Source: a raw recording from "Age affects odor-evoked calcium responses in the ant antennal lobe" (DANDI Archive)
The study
The authors image calcium in the antennal lobe of living clonal raider ants (Ooceraea biroi) given five general odorants or two alarm pheromones, at 3% or 48%, or the paraffin oil solvent. They ask whether odour coding differs between young, nurse-like ants (about two weeks old) and older, forager-like ants (about two months old).

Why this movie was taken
It is one of many recordings, not chosen for what it shows. A 20-day-old worker gets 48% ethanol, a general odorant, triggered from 2.4 to 7.4 s. GCaMP6s (brighter when calcium rises) is in Orco-positive olfactory sensory axons in the glomeruli of the right antennal lobe. Up is lateral, right is anterior, but the picture may be rotated or mirrored. Two-photon; 40 volumes, 1.21 s apart, 0 to 47.18 s; 0.385 µm per pixel. Top row: mean of 4 planes 25-70 µm deep; bottom row: mean of 4 planes 85-130 µm deep, with separate contrast. Left: fluorescence. Right: change from the mean of the first 3 volumes (dark grey none, brighter a rise, black a fall). Only 8 of 33 planes are used, so some glomeruli are missed. Planes are aligned in x and y only: depth shifts can cause flicker or lobe-wide mottling, and bleaching slow dimming.

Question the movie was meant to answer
Does calcium in the glomeruli change when ethanol is given, and if so where, when and for how long?

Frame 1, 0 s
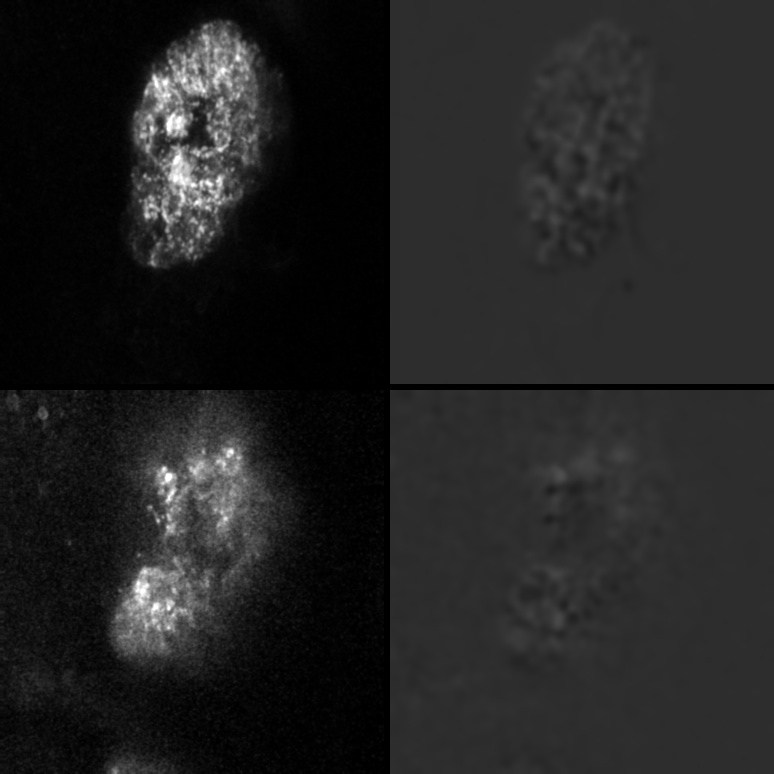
The resting antennal lobe, the ant's first olfactory centre, is waiting for odour. Orco-positive sensory neurons have their cell bodies in the antenna and send axons here, where those sharing an odorant receptor are thought to converge on the same glomerulus. Odour binding opens receptor-Orco cation channels, spikes travel down the axons, and calcium enters the terminals to drive transmitter release onto projection neurons and local interneurons. GCaMP6s reports that presynaptic calcium, so this movie shows the lobe's input; its partner neurons are unlabelled.

In the shallower planes, labelled terminals fill an almost continuous, finely granular neuropil of tightly packed glomeruli. The unlabelled gap near its middle is probably tract or the processes of other neurons. Deeper, the axons form a rounded cluster and a looser, patchy group beside it. Resting brightness reflects axon density and reporter expression as well as calcium, so the brightest patches need not be the most active.

Ethanol is not due until 2.4 s, and the change maps show only weak, fine mottling, with no glomerulus standing out. This volume is also part of its own baseline, so that mottling is best read as noise or slight movement. The test is whether ethanol recruits a few glomeruli, many, or none, and how long their calcium stays raised.

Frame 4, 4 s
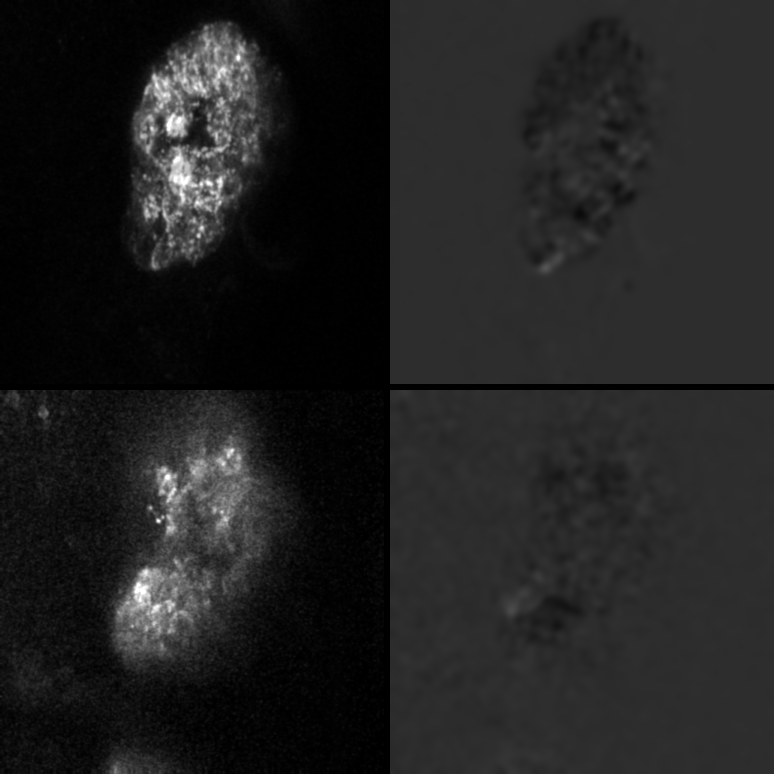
Ethanol delivery was triggered about 1.2 s ago, but the sensory axons do not yet show a convincing calcium response. The shallow neuropil has been dimming slightly with every volume since the recording began, and is now about 5% below baseline in a patchy way. Only two small spots rise: a thin streak at the lobe's probable medial tip, and a patch on the margin of the deeper rounded cluster.

An activated glomerulus should brighten as a compact, rounded unit, because its terminals share a receptor and would load with calcium together. Both of these rises instead hug an edge and sit beside a fall, which fits slight tissue movement better. Either could still be an early response if it grows and holds its place.

The broad dimming began before the odour was triggered, so it is poor evidence for inhibition of the terminals; bleaching or slow settling of the tissue explains it more simply. Odour travel and GCaMP6s's slow rise could still be delaying a visible signal.

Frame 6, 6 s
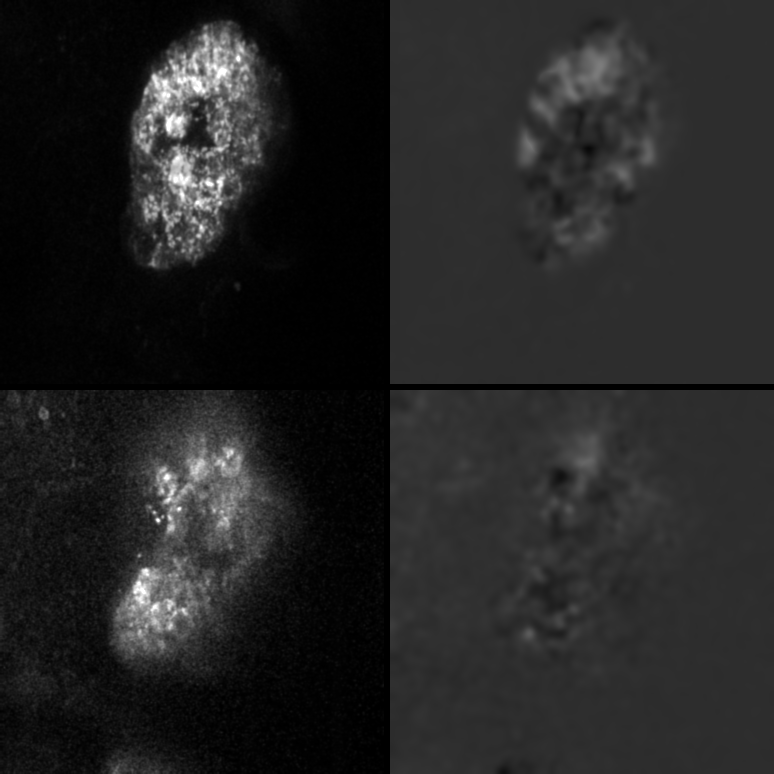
Ethanol now seems to be driving sensory axons in several parts of the lobe, so calcium is building in their terminals while the odour is still on. About 2.4 s after the trigger, a compact patch on the probable posterior margin of the shallow neuropil and a fainter area near its lateral end rose first. Both have since strengthened in place, joined by patches on the opposite margin and toward the medial end. This growth in fixed places fits glomeruli loading with calcium better than a twitch; the 4 s streak and deep patch have not persisted, supporting movement for those.

The recruitment is regional: the shallow centre stays at or below baseline, and deeper only a patch at the lateral end rises clearly, while the rounded cluster shows just mottling. Probably several receptor types respond to this strong dose, at different speeds or sensitivities. The central falls could be presynaptic inhibition, but a depth shift could also cause them and distort the rises.

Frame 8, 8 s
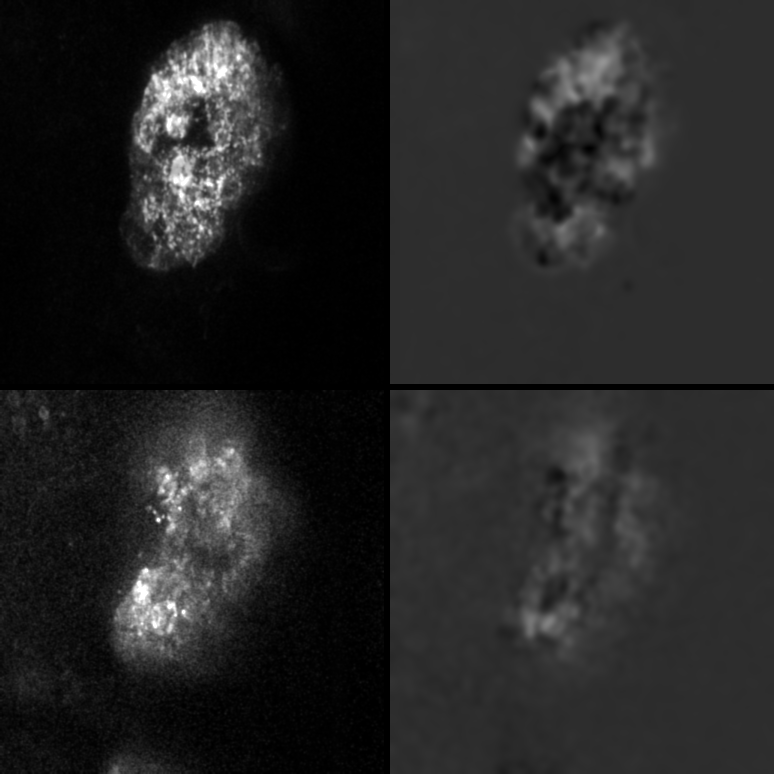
Sensory axons at the lateral end of the lobe keep loading with calcium until about when ethanol shuts off, and then the tissue probably shifts in depth. Just before the 7.4 s offset, the lateral shallow patches strengthen and merge into a broad active region, while the deeper lateral patch beneath reaches its brightest. Continued growth in one place across both depths supports sustained receptor drive, probably in several neighbouring glomeruli.

About 1 s after offset, the lateral shallow rise persists, somewhat more broken, and the deeper patch weakens. Lingering odour, continued firing or slow calcium clearance and GCaMP6s decay could all hold the signal up.

The shallow centre meanwhile drops sharply within one volume, as a rounded outline emerges at the lobe's medial-posterior edge and deeper anterior neuropil brightens in a band. Together these suggest different tissue entering the planes, so the central fall is poor evidence for inhibition. The medial rise in the deeper rounded cluster has built since 6 s, so it may include a real response, but movement now confounds it.

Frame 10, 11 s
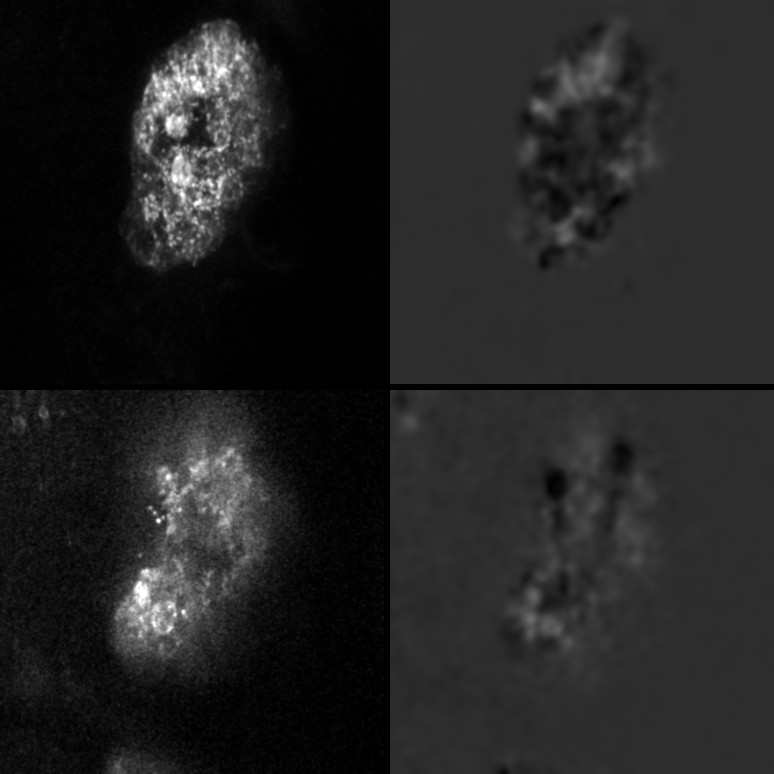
Ethanol input is probably subsiding, but unevenly. About 3.5 s after offset, the sensory axons at the lobe's lateral end still hold a shallow calcium rise in the same place, now narrower and about half its peak, while the deeper lateral patch has fallen to about a third of its own. The persistence at both depths fits lingering odour or continued firing in some receptor types, with slow GCaMP6s decay stretching the tail. The broader medial shallow rise broke up by 10 s, leaving only a small patch, so much of it may have been movement.

In the deeper lateral group, two compact falls strengthen in place over successive volumes. Their glomerulus-like size allows for suppressed firing or presynaptic inhibition by local interneurons. However, a ring-like glomerular outline has come into view in the rounded cluster and the lateral neuropil has changed texture, so bright terminals leaving the planes is at least as likely. The rounded cluster's own rise weakens but persists, and remains ambiguous for the same reason.

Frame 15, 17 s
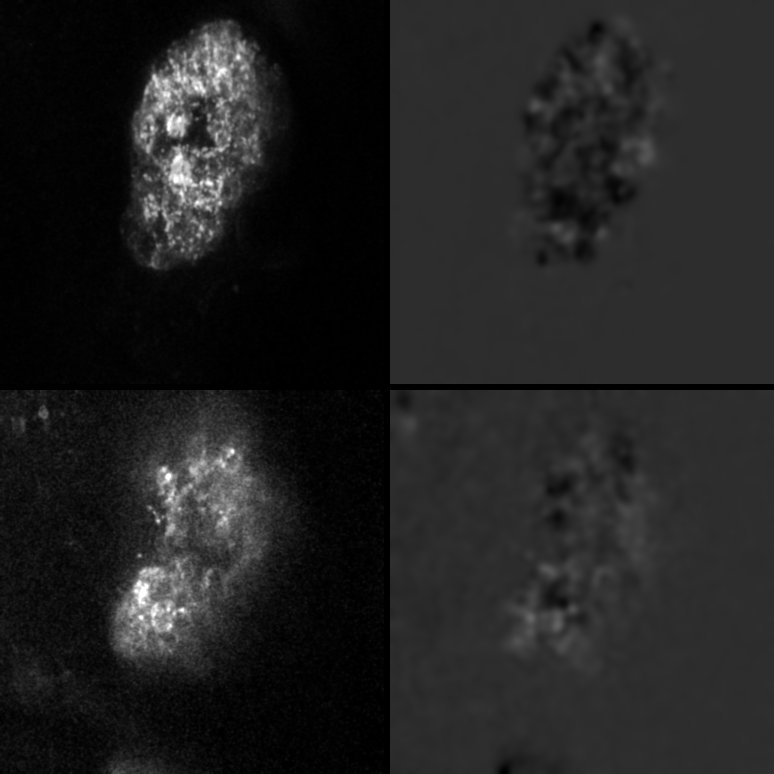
The lateral sensory axons are returning toward resting calcium, as expected once ethanol drive fades and pumps clear their terminals. Their shallow rise weakens gradually in place, shrinks to a small remnant by about 15 s, and is almost gone about 9-10 s after offset. Such a long tail probably includes lingering odour or continued firing as well as slow GCaMP6s decay.

A compact patch on the anterior margin now outlasts it, and a small medial patch lingers faintly. Receptor types may differ in how long they fire, but the anterior patch sits at the lobe's edge beside a strong, changing fall, so displacement remains plausible. The wider shallow neuropil stays below baseline, which could reflect bleaching, depth shift or reduced firing.

Deeper, the two lateral falls weaken unevenly over about 12-15 s, and bright terminals are more visible there again. Tissue moving partly back explains this well, though relief of inhibition is possible. The rounded cluster's patchy rise has shrunk to about half its 8 s peak, more slowly than the lateral rise. A slow decline leaves an ethanol response possible, but the ring-like outline that accompanied the rise is still in view, so movement continues to confound it.

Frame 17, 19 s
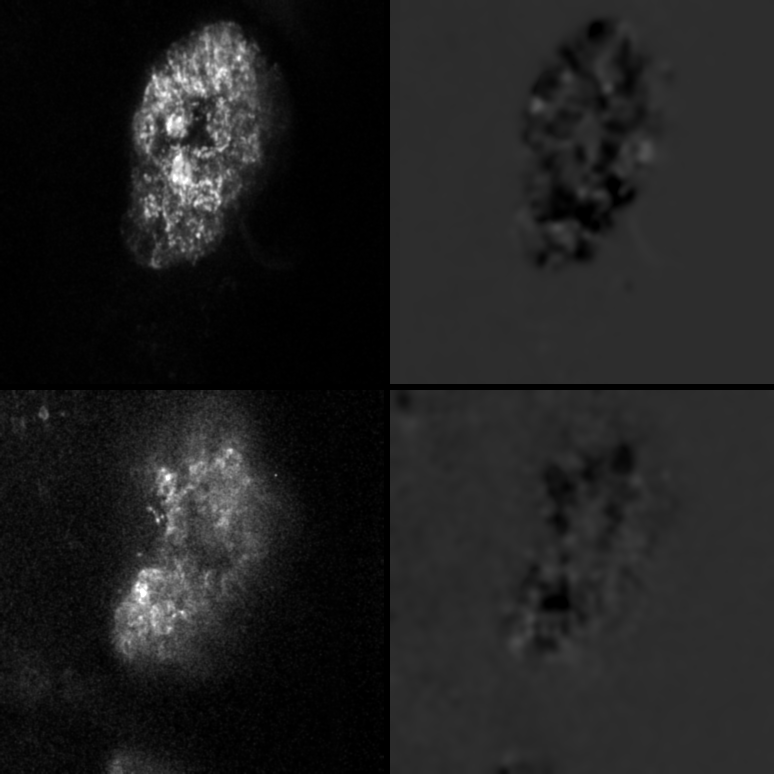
The sensory axons show no renewed ethanol response. About 12 s after offset, the lateral rise has essentially gone, and the patch on the shallow anterior margin weakens but holds its place. This would fit terminals slowly clearing calcium, though its edge position keeps movement possible.

The main change is probably mechanical. In the deeper rounded cluster, the patchy rise, already shrinking by 18 s, is lost within one volume except for a faint remnant at its medial-posterior edge, while falls deepen there and across the lateral group. In the shallow neuropil, falls also merge into a band near the medial end. The cluster's ring-like outline blurs at the same time, so the brain has probably shifted slightly in depth. A thin curved process just outside the lobe is no guide to this, because it has been fading in and out since before the odour.

The sudden loss does not resemble calcium clearing at its own pace, so movement now dominates the cluster's signal; whether its earlier rise included any ethanol response stays open. The axons could be firing less, but these falls alone do not show inhibition.

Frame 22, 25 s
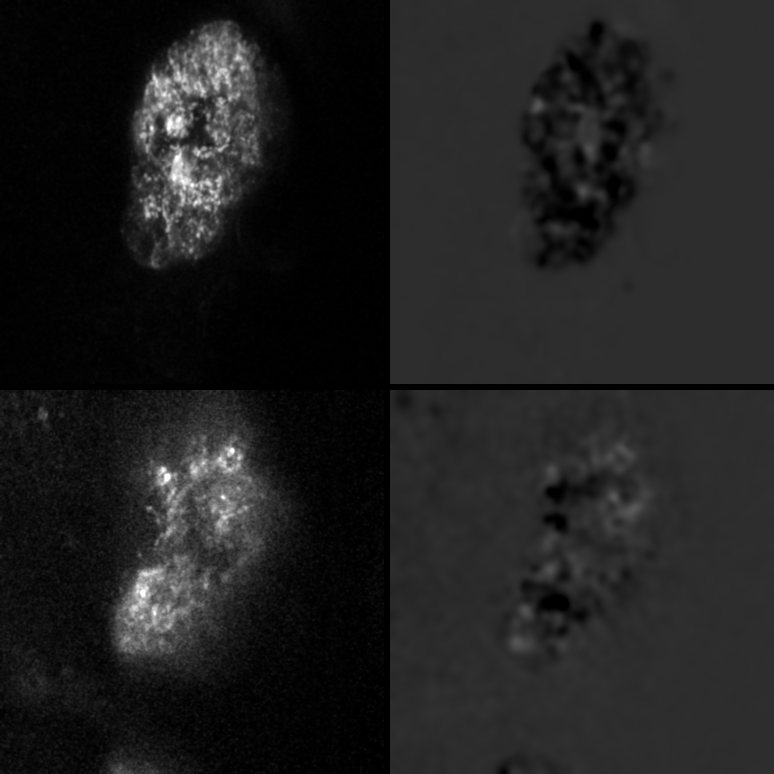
The sensory axons show no credible new ethanol response; the last possible trace of the odour fades while the brain keeps shifting slightly. By about 18 s after offset, the shallow anterior-margin patch has dwindled to a faint remnant in place, which fits slow calcium clearance but could still be an edge effect.

The shallow falls deepen and spread across most of the neuropil without picking out particular glomeruli. Bleaching, displacement or a lobe-wide drop in resting calcium could each contribute.

In the deeper planes, compact falls now sit together on the posterior side of the lateral group and vary from volume to volume, as does the rise at the rounded cluster's medial-posterior edge. The fall that marked the group's anterior side at 11 s has instead given way to a weak rise. Terminals that dim in one volume and brighten in another, with no odour present, fit repeated small depth shifts better than switching inhibition. The lateral-anterior brightening at 25 s also arrives in one volume as the neuropil's texture sharpens, so it too is probably movement rather than delayed firing.

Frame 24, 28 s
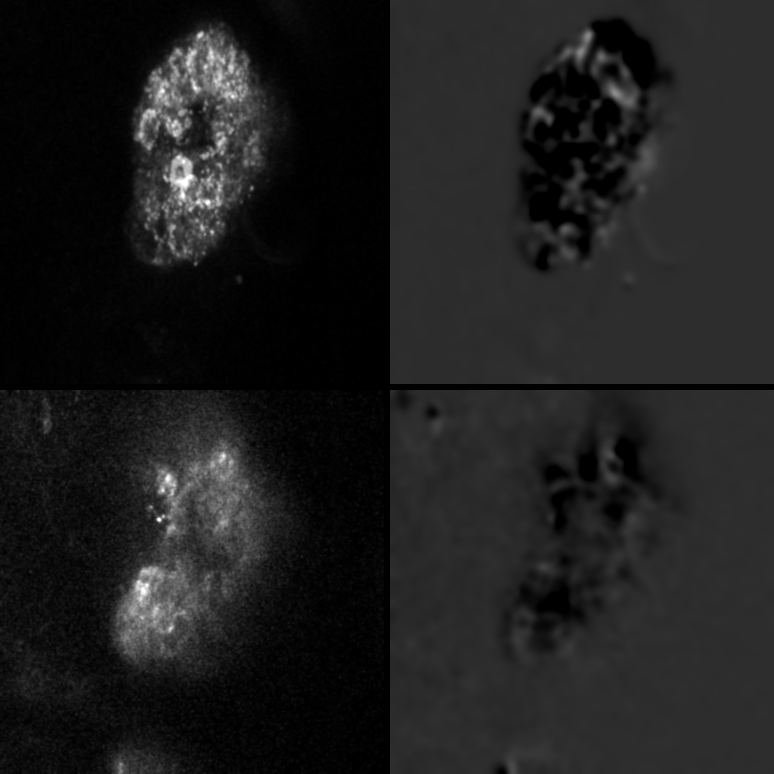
The ant's brain has probably made its largest shift so far, and the sensory axons give no readable sign of new ethanol-driven calcium about 21 s after offset. Little changes up to 27 s, apart from the deeper lateral-anterior brightening fading, as expected if it was movement. Within the next volume, falls cover most of the shallow neuropil, its lateral tip narrows, and a strong fall along the lateral-anterior edge is paired with a rise just inside it, as when a bright border moves inward.

The anatomy changes too. Ring-like glomeruli appear just medial to the central gap and on the posterior margin, and the deeper lateral terminals blur. In honeybee workers, stained sensory axons branch mainly in the outer regions of a glomerulus (PMC4148592), so if ants are similar, a ring is probably a slice through its poorly innervated core.

Simultaneous inhibition of the terminals would dim glomeruli without redrawing them. Muscle contraction or haemolymph pumping may have moved the brain, but neither is visible.

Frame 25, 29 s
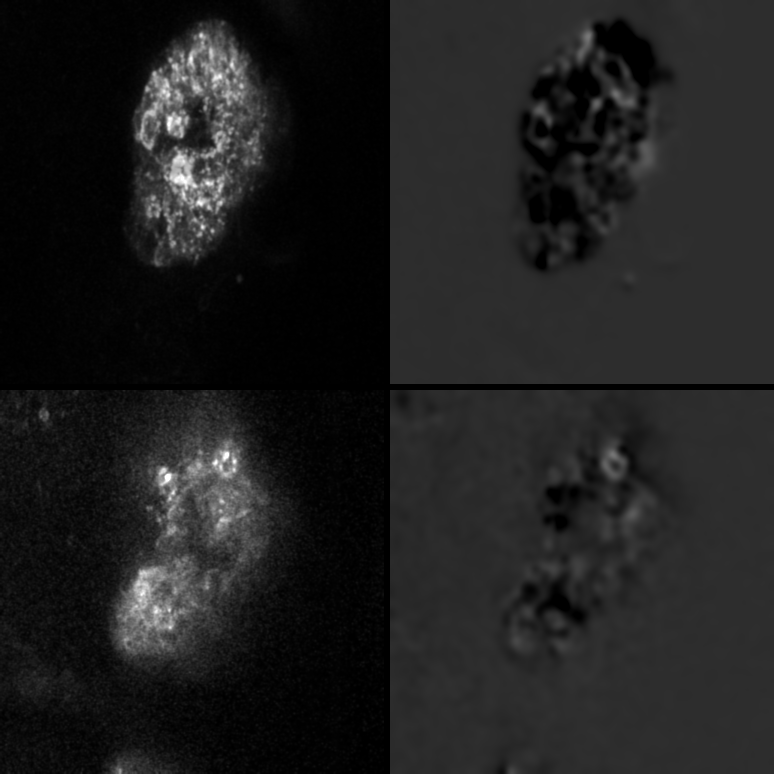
The brain is probably still moving in depth, carrying different slices of the glomeruli through the planes, and the sensory axons show no convincing late ethanol response about 22 s after offset. In the shallow neuropil, the glomerulus just medial to the central gap loses its dark core and looks solid within one volume, as if the slice had passed from its core to its terminal-rich cap. The posterior-margin ring remains, a smaller one emerges farther medially, and the curved process outside the lobe fades.

Deeper, the blurred lateral terminals sharpen into two compact clusters as the falls around them weaken. The lateral-anterior cluster now carries a small, ring-shaped rise, tempting to read as one glomerulus's terminals firing. Its abrupt arrival alongside this redrawn anatomy instead suggests its shell entering focus. The shallow falls mostly persist, so the tissue has not returned to its resting position.

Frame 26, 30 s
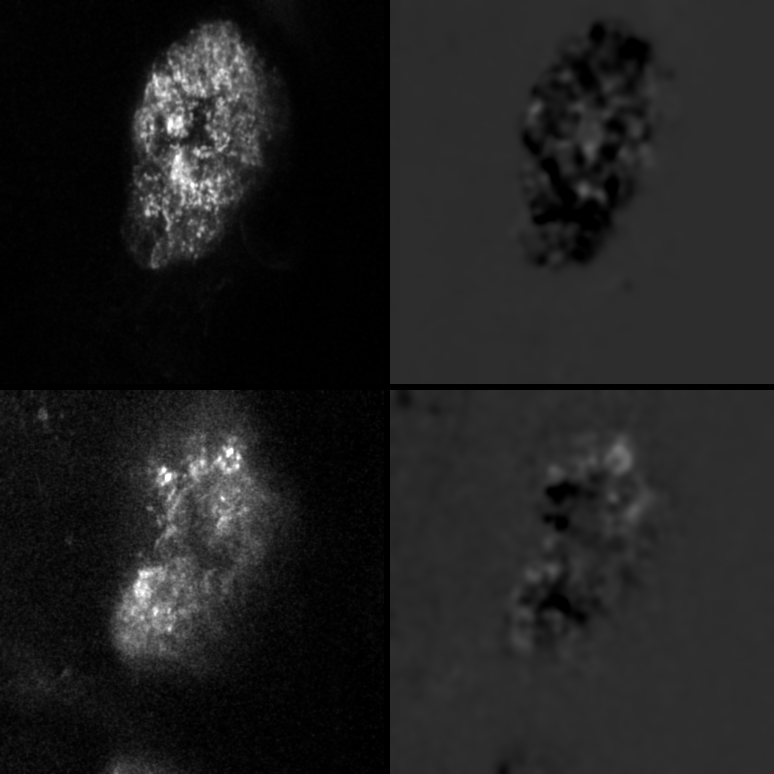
The ant's brain has probably recoiled from its 28 s displacement, and the sensory axons still give no convincing ethanol signal about 23 s after offset. In the shallow neuropil, the lateral tip broadens again, the strong lateral-anterior fall breaks up together with the rise beside it, and the posterior-margin ring gives way to granular terminals. Paired changes that vanish together fit a displaced border returning better than axons recovering from inhibition.

The shallow terminals are nearly back to the pattern they had just before the lurch, including the band of falls across the medial part of the lobe and the weak rises near the central gap. Those features therefore belong to the slowly altered, dimmer state that preceded the lurch, and none of them looks like a glomerulus newly responding.

Deeper, the return is less exact. The two compact posterior falls in the lateral group strengthen, and the lateral-anterior rise stays stronger than before the lurch. It loses its hollow centre and becomes a softer patch, supporting a changing slice through that glomerulus over terminals firing.

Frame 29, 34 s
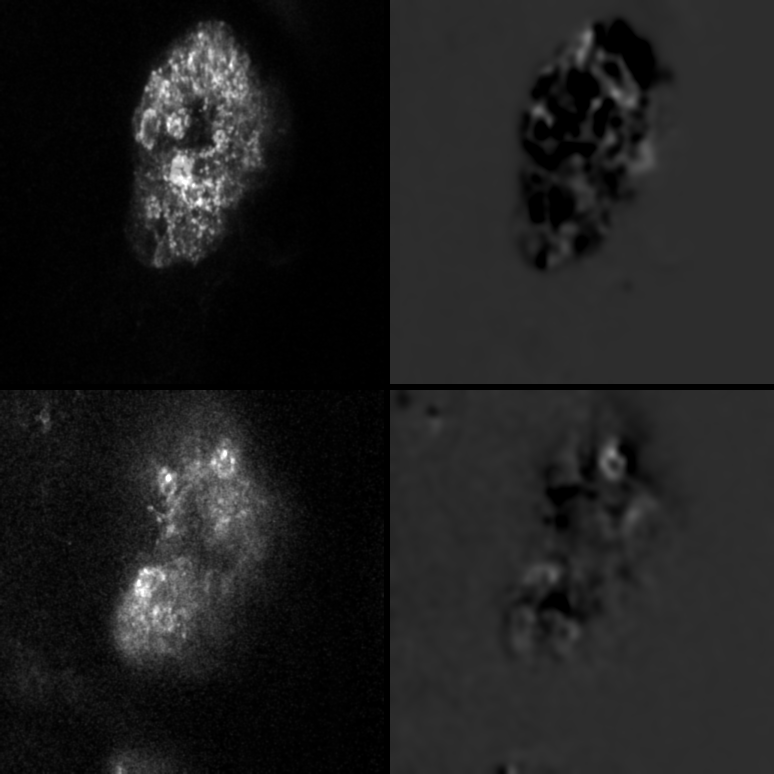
The ant's brain probably settles back toward its resting depth and then lurches away again, while the sensory axons give no convincing ethanol signal 24-27 s after offset. Through 31 s little changes. By 33 s the shallow falls soften over much of the lobe and the deeper lateral-anterior glomerulus's rise nearly disappears. One volume later the 28 s pattern returns: a strong lateral-anterior edge fall with a rise just inside it, and ring-like glomeruli on the posterior margin and medial to the central gap.

The same anatomy reappearing in the same places suggests the planes are revisiting a similar depth. Bleaching cannot reverse, so it explains at most the mild dimming left at 33 s.

Deeper, the lateral-anterior rise returns as a sharp ring flanked by falls, and another ring sharpens in the rounded cluster. Synchronous firing is possible, but such abrupt reversals with redrawn outlines better fit terminal-rich shells re-entering the planes.

